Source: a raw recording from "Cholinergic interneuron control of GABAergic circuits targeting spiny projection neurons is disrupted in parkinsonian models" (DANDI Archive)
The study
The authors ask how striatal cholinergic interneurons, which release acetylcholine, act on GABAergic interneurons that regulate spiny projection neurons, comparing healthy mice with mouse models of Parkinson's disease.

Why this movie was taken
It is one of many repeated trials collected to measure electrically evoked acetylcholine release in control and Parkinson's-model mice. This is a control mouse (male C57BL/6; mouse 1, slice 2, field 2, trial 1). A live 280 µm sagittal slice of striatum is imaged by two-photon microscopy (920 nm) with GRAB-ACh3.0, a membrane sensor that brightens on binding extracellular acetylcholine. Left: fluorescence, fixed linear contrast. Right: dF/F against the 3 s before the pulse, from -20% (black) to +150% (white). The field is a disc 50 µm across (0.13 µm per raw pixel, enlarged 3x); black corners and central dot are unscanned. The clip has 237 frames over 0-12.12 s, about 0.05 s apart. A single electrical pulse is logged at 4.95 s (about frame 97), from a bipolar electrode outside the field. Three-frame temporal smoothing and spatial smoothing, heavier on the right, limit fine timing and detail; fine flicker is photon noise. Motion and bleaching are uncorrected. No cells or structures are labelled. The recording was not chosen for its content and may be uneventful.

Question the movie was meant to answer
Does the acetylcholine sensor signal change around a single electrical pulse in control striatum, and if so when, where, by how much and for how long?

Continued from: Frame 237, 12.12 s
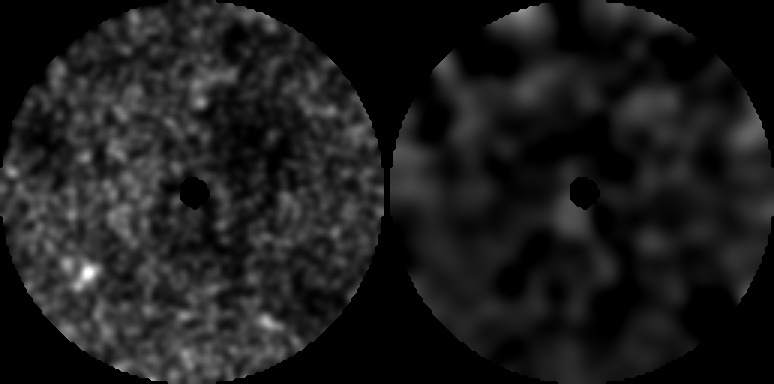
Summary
Striatal cholinergic interneurons supply acetylcholine through dense, branching axons, and acetylcholinesterase breaks it down. GRAB-ACh3.0 on membranes in the neuropil reports the balance of release and clearance, delayed by its own binding and unbinding. Before the pulse the tissue showed no coordinated release; local patches came and went like noise. A field-wide fall of about 9% over the first 1.8 s also occurs in other control trials and probably comes from the start of scanning or early bleaching. Around the pulse logged at 4.95 s, sensor signal rose across most of the neuropil, first clearly at 4.93 s, because that frame spans the pulse and smoothing mixes in the next. Average dF/F peaked near 56% at 5.03 s, then fell to 49% at 5.08 s, 35% at 5.19 s, 24% at 5.29 s, 15% at 5.44 s and 10% at 5.60 s, and was 2-3% at 6.06 s. This fits one synchronous volley of release followed by rapid clearance. A few sites dimmed more slowly. No second shared rise or abrupt dip followed through 12.12 s, only a slow slide of 3-4%, probably bleaching. The large dark area, about 12 by 15 µm, responded weakly and the dim central area not at all; both are probably cell bodies, and the tissue stayed in place.

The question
Yes: the sensor signal rises around the single pulse. This trial answers clearly whether, when, how much on average and how long. The rise spans most of the neuropil, sparing sensor-poor dark areas. It appears at 4.93-4.98 s, peaks near 56% at 5.03 s (most tissue 20-85%), loses half by about 5.25 s, decays with a time constant near 0.3 s and is near baseline by about 6.06 s. Where is less certain: neuropil near the edge on the bright spot's side responds most, near 100%, but no release site is identified. The apparent centre-first onset matches other control trials and probably reflects scan order. Smoothing blurs onset by about a frame and probably lowers the peak. The other control trials checked also peaked at about 5.03 s, but from about 20 to 75%, so one unblocked trial cannot establish typical size, mechanism or any Parkinson's-model difference.

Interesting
1. Acetylcholine rose across the field within about 0.1 s. Many varicosities probably released together, so neighbouring cells may share one signal. I am fairly confident of the breadth, less of the mechanism, because scan order and diffusion over a few micrometres would hide a wavefront. Tetrodotoxin or calcium removal, plus faster line scans, would test it.

2. The average signal lost half its peak in about 220 ms, yet a 2 µm punctum stayed near its peak until about 5.44 s, and neuropil near two edges also lagged. An acetylcholinesterase inhibitor prolongs this sensor's transients in striatal slices [PMC13449880], and another control trial halved in about 100 ms, so sensor unbinding is unlikely to be the whole limit. Confidence is high for the average speed, moderate for the slow sites and low for their cause. Repeated trials in the same field, with and without an inhibitor, would test whether clearance differs locally.

3. No abrupt shared dip or rebound followed the transient. Interneurons may not have paused together, or ambient acetylcholine may bind too little sensor to reveal a pause. I am confident that no large change occurred, but unsure about firing, and slow drift limits small effects. Cell-attached recordings during imaging, with a muscarinic antagonist to find the sensor's floor, would separate these.

